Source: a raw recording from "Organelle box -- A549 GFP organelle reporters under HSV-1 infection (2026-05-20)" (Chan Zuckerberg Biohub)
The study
Live A549 human lung adenocarcinoma cells, each well carrying one of eight GFP-tagged organelle markers, were left uninfected or infected with mCherry-tagged herpes simplex virus 1 (HSV-1) at MOI 3 and imaged on a spinning-disk confocal. The collection allows organelles to be followed with and without infection.

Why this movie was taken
It is one of nine uninfected control fields (well A4) for this marker; sixteen infected fields come from well B4. Nobody chose it for what it shows, so it may be uneventful. Top left: GFP-tagged VPS35, marking retromer / endosomes, as a maximum projection that may not span the cells' whole depth. Top right: label-free phase, one plane. Bottom left: virus mCherry channel, one plane; no virus was added here. Bottom right: Hoechst (DNA), one plane. Eight frames, at 0, 3, 6, 9, 12, 15, 18 and 21 h after virus was added to the infected wells; cells can move, divide or detach unseen between frames. 0.349 µm per pixel. Fluorescence is shown at gamma 0.7 with fixed contrast; the brightest parts can saturate. Bleaching, drift and focus are uncorrected. Fields of one well may overlap and are not independent replicates.

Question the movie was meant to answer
Without virus, do the VPS35 signal, cells and nuclei change over 21 h, and if so how?

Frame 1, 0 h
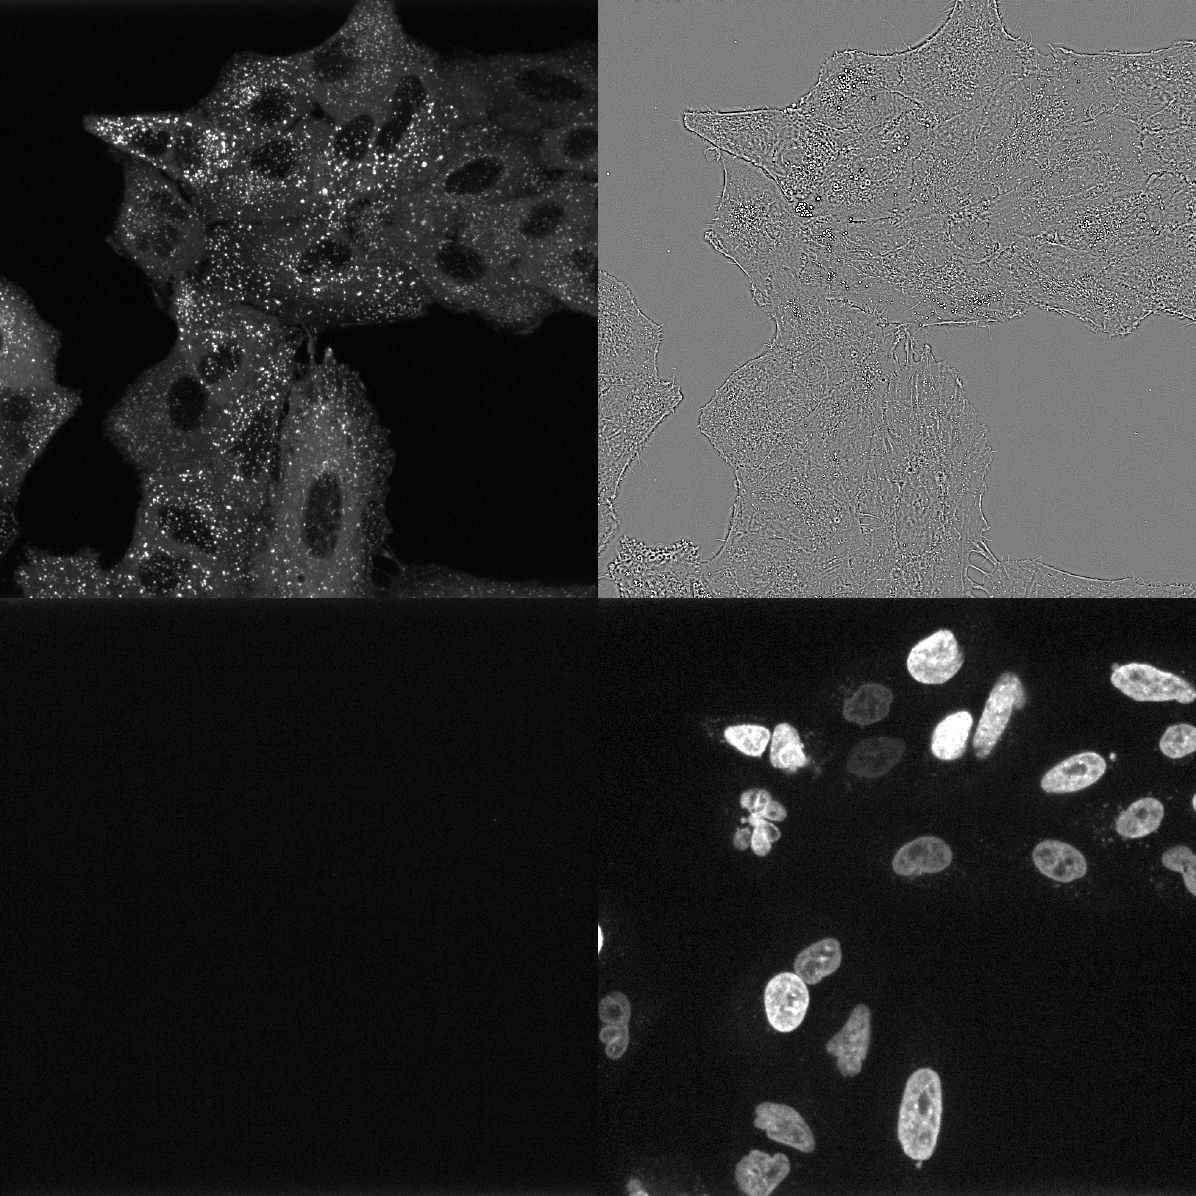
These A549 cells, a lung adenocarcinoma line, are sorting membrane proteins through endosomes. VPS35 is the scaffold of retromer, which it forms with VPS26 and VPS29. In other work, retromer cycles between cytosol and endosomal membranes, where it helps return receptors to the Golgi or plasma membrane and spares them lysosomal degradation. This uninfected well shows how much that system changes through growth, migration, division and imaging alone, the baseline for judging HSV-1 effects.

At 0 h the cells form flat, cohesive islands with open substrate to spread into. VPS35 occupies many discrete puncta, presumably retromer-bearing endosomes, over a cytosolic haze largely excluded from nuclei. The balance differs between cells: several are packed with bright puncta, whereas the large elongated cell at the lower island's free edge has a stronger haze and finer puncta, perhaps reflecting expression level or membrane recruitment.

Most nuclei are smooth, oval interphase nuclei. One cell at the left margin has a nucleus split into a cluster of lobes; because it remains spread and attached, an earlier faulty mitosis seems likelier than apoptosis, though one frame cannot settle this. Hoechst brightness varies widely, probably through dye uptake or efflux, DNA content and nuclear height in the single plane. The mCherry channel is essentially empty, as expected without virus.

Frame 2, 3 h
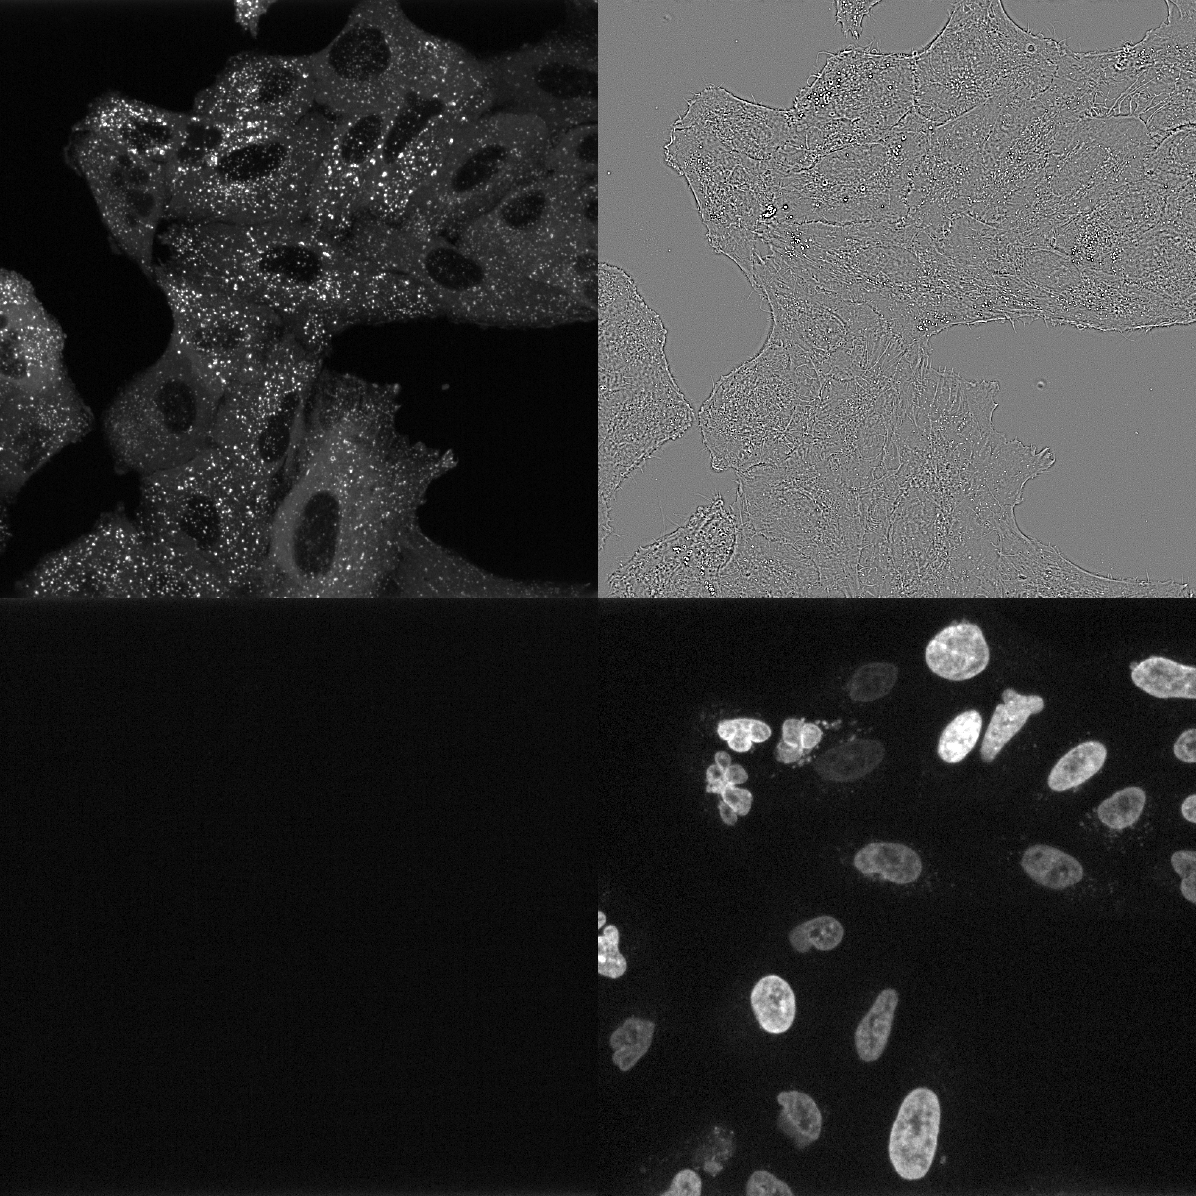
The cells keep migrating and remodelling their edges while retromer stays distributed much as before, in bright puncta over a cytosolic haze. At the upper island's left tip, the long pointed protrusion has pulled back into a broad, rounded margin. The large hazy cell of the lower island has pushed out ruffled lobes over open substrate, probably through actin-driven protrusion, and still carries fine VPS35 puncta.

Nuclei change more. Beside the retracted tip, one nucleus that was smooth at 0 h is now multilobed, and its neighbour, which already overlapped an extra lobe, has opened into three; the adjacent lobed nucleus persists and its cell remains spread. This argues further against ordinary apoptosis in that cell, but weakens the case for a mitotic origin: lobes can appear within 3 h, so cytoskeletal squeezing or envelope folding during retraction is plausible. Rapid failed mitosis remains possible, since the gap was not imaged. Elsewhere, nuclei bend or smooth out as cells shift. The mCherry channel stays empty, so none of this requires virus.

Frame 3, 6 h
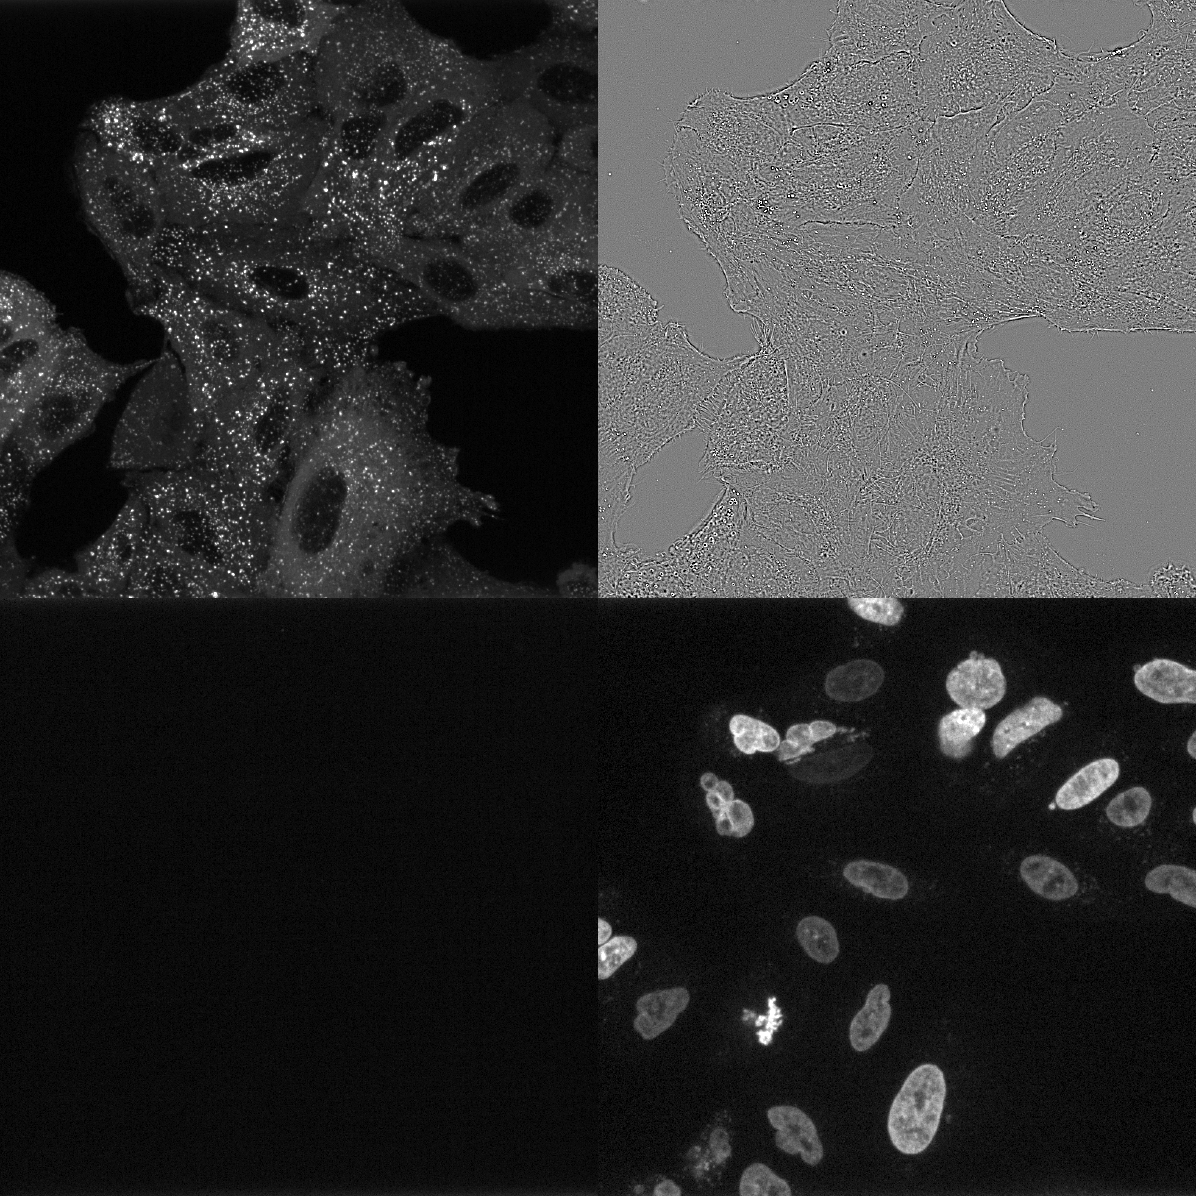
One cell at the lower island's left edge has entered mitosis. Its smooth interphase nucleus has become intensely bright, compact chromosomes in a ragged plate with some material off to one side, which suggests prometaphase with chromosomes still aligning, though a faulty alignment is possible. The dark nuclear outline in its VPS35 haze has gone, consistent with envelope breakdown letting cytosolic VPS35 into the former nuclear space. The cell shows few puncta, but it was already relatively sparse at 3 h, so this need not mean mitotic release of retromer from endosomes. It remains angular rather than fully rounded.

Around it, the islands are closing up: the left island now reaches this cell, a cell from above has joined the upper island, and the hazy cell keeps advancing its ruffled lobes. Most neighbours keep abundant VPS35 puncta. The multilobed nuclei rearrange but persist in spread cells, making ordinary apoptosis less likely still. The mCherry channel remains empty.

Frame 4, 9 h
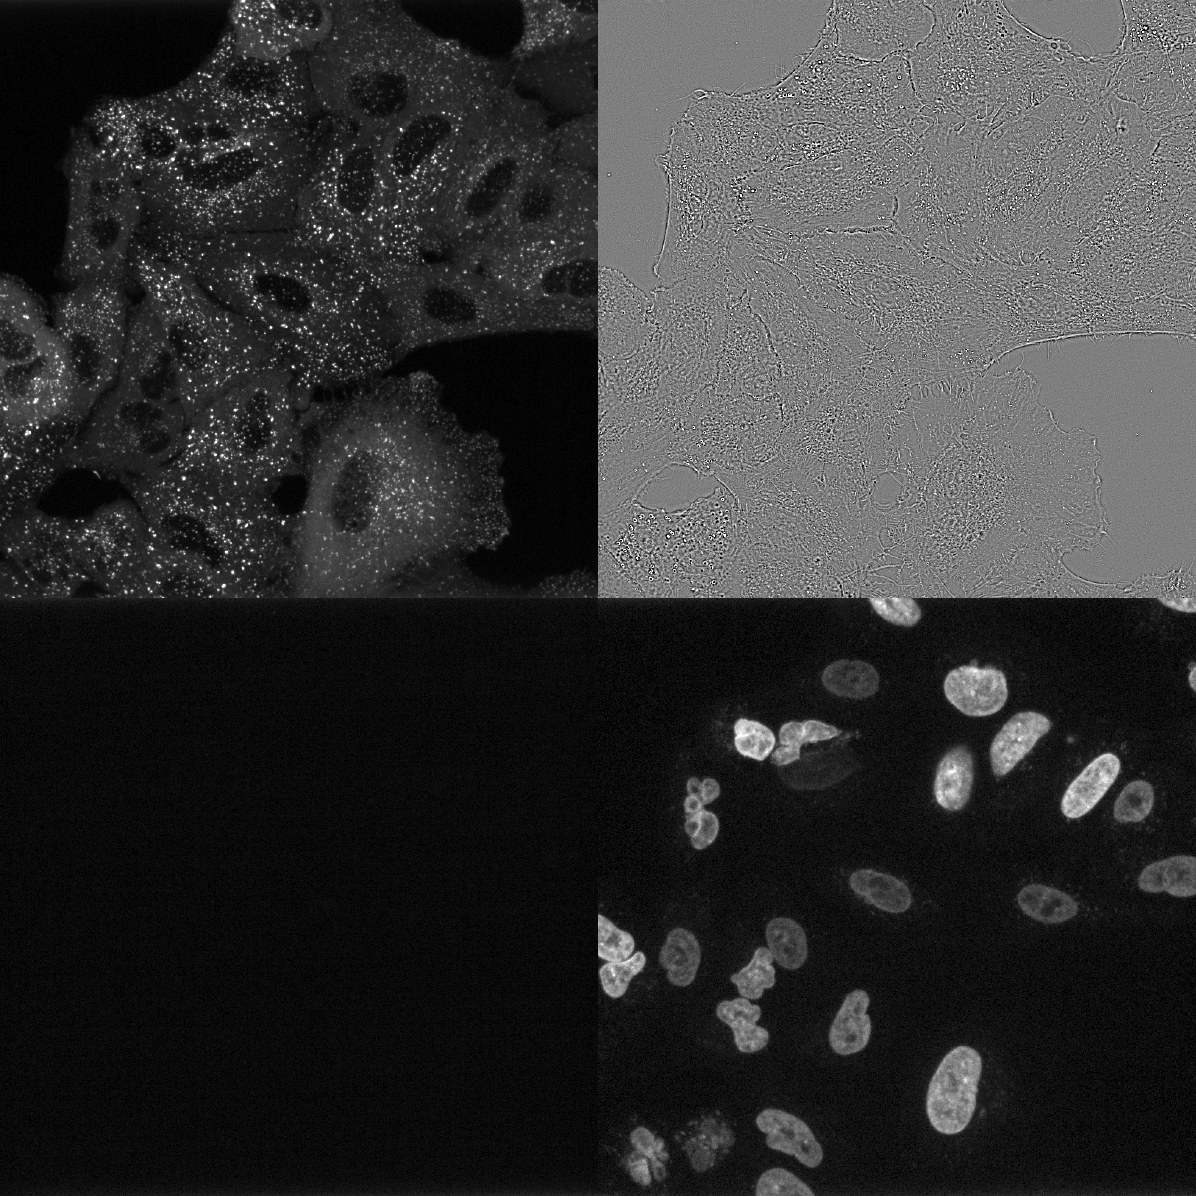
The mitotic cell has divided. Its compact chromosomes are replaced by two neighbouring, decondensed nuclei, and dark nuclear outlines have returned in the VPS35 haze, so the envelopes have re-formed and exclude cytosolic VPS35 again. The daughters have already spread among their neighbours but carry few puncta, like the parent. Both nuclei are notched and lobed, perhaps from uneven chromosome segregation at the ragged plate or simply from early G1 reshaping; division can therefore leave lobed nuclei here.

Of the two multilobed nuclei near the upper island's tip, one has become more compact with less distinct lobes, which favours reversible folding or squeezing; the other stays stretched into separate lobes beside a dim neighbour. The more fragmented cluster below them also keeps its separate lobes in a spread cell, more like a lasting mitotic defect.

The islands have merged along the left, leaving small gaps there, while a broad stretch of substrate stays open ahead of the hazy cell. That cell still advances its ruffled edge, with puncta now clearer around its nucleus, possibly from redistribution or more membrane-bound retromer. The mCherry channel remains empty.

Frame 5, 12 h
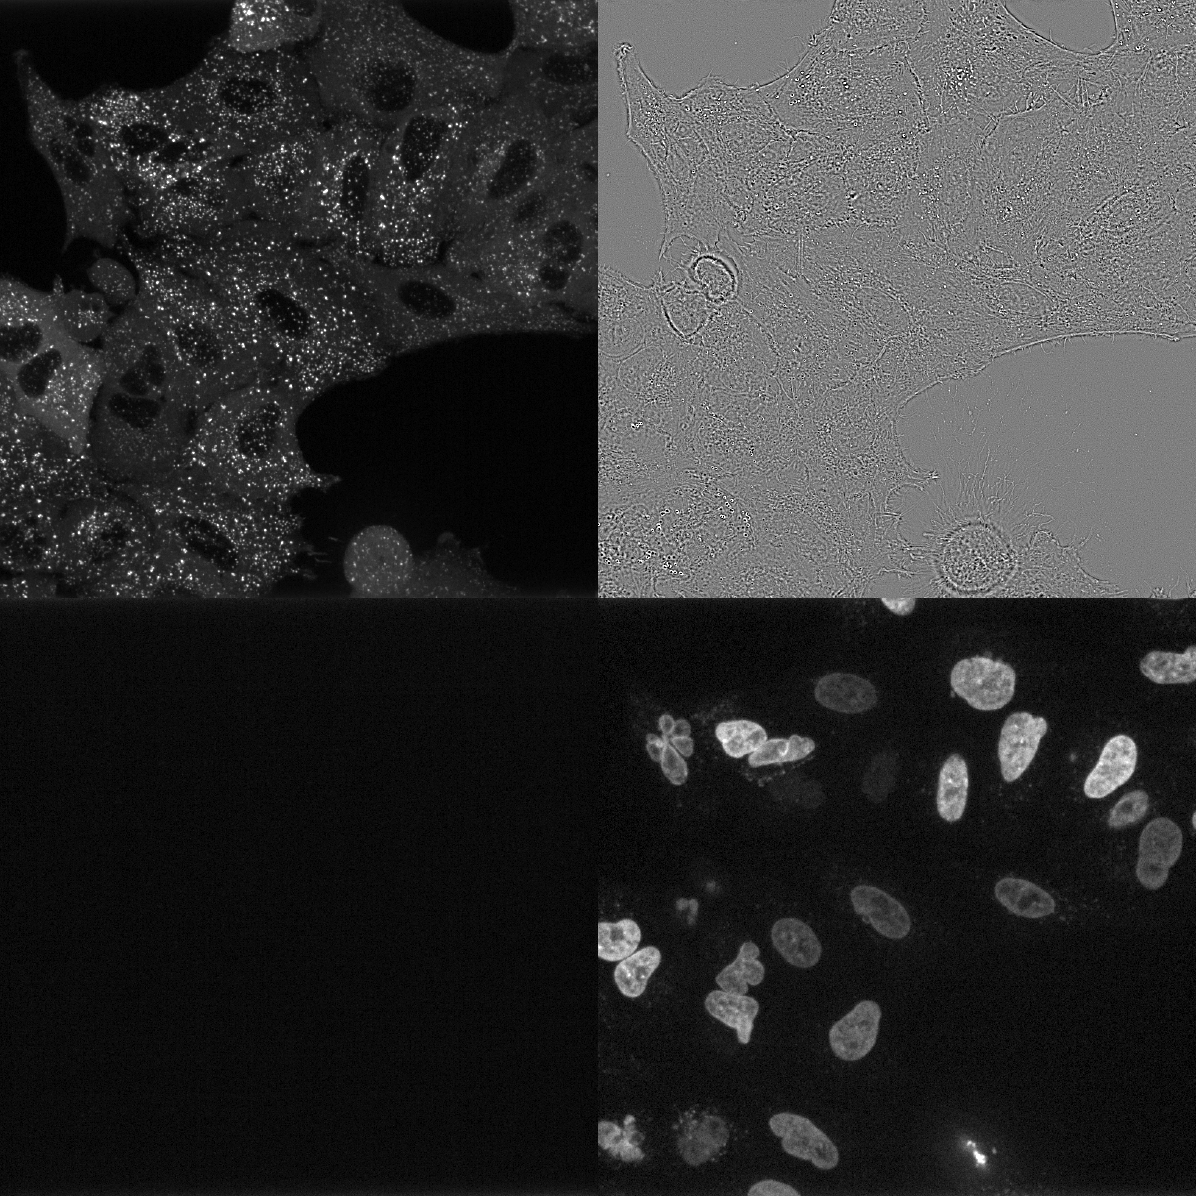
The large hazy cell has most likely rounded up, losing its spread lamella and leaving open substrate where it had met the island. A round cell close to its former position is ringed by fine radial fibres, like adhesions left on the substrate, and VPS35 puncta persist over its haze. Its large nucleus has become a small, intensely bright mass. Mitotic rounding, with the single plane cutting only part of the chromosomes, would fit, but so would dying, condensed chromatin.

At the left edge, a cell with an oval nucleus has been replaced by two rounded bodies with faint DNA fragments, either a newly divided pair above focus or a dying cell; a gap has opened beside them. One dim nucleus below the tip is now two, perhaps from an unseen division.

The fragmented nucleus survives as a rosette in its re-extended cell, and the recent daughters remain lobed. Retromer puncta persist elsewhere and mCherry is empty, so this turnover needs no virus.

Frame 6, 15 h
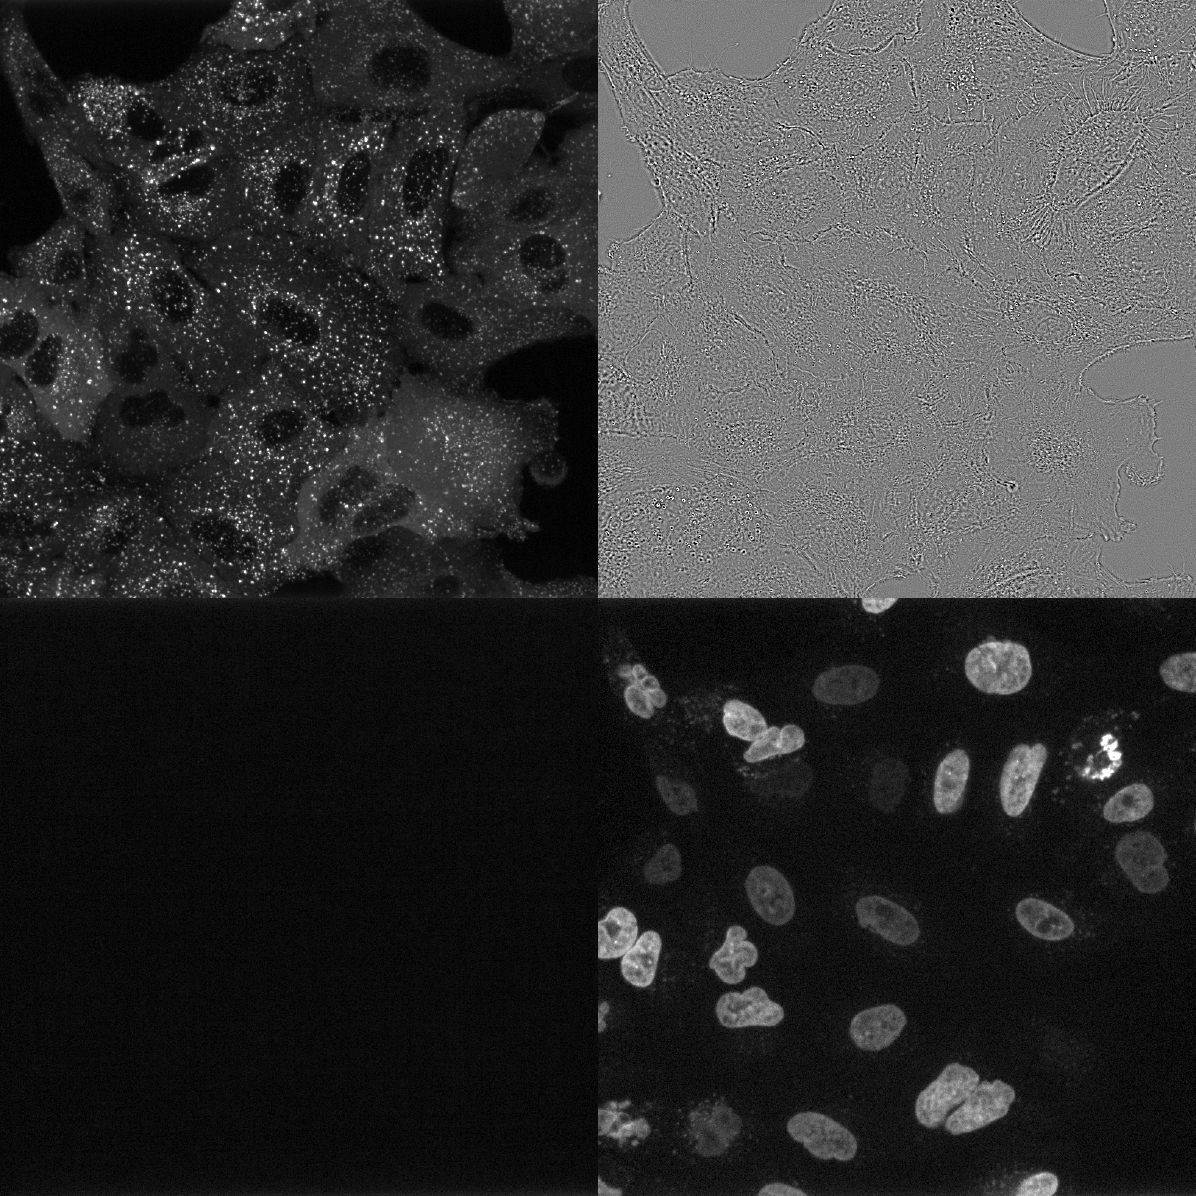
Two of the uncertain cells at 12 h now look like mitotic exits rather than deaths. Where the hazy cell had rounded up, two large, decondensed nuclei lie side by side in strongly hazy cytoplasm that has spread again, with ruffles reclaiming open substrate. Mitotic exit and re-adhesion thus fit within 3 h, but the division looks abnormal: a thin seam in the haze, with a refractile knot on a tether that could be a midbody remnant, runs between the part holding both nuclei and a larger part with no nuclear outline. That part has its own granular patch and VPS35 cluster about 38 µm from the nuclear pair, perhaps around a microtubule-organizing centre. Cytokinesis may have left both chromosome sets in one daughter, though overlapping lamellae remain possible. The rounded pair at the left edge has likewise flattened into cells with dim, intact nuclei, closing the gap there.

Another cell, in the right part of the sheet, has entered mitosis. Its bright oval nucleus has condensed into a ragged chromosome ring, suggesting prometaphase; its body has narrowed, leaving retraction fibres, its VPS35 haze has lost the nuclear outline, and its puncta have moved to the cell's rim.

The rosette nucleus and the earlier lobed daughters persist in spread cells. Neighbours keep their retromer puncta, and mCherry remains empty.

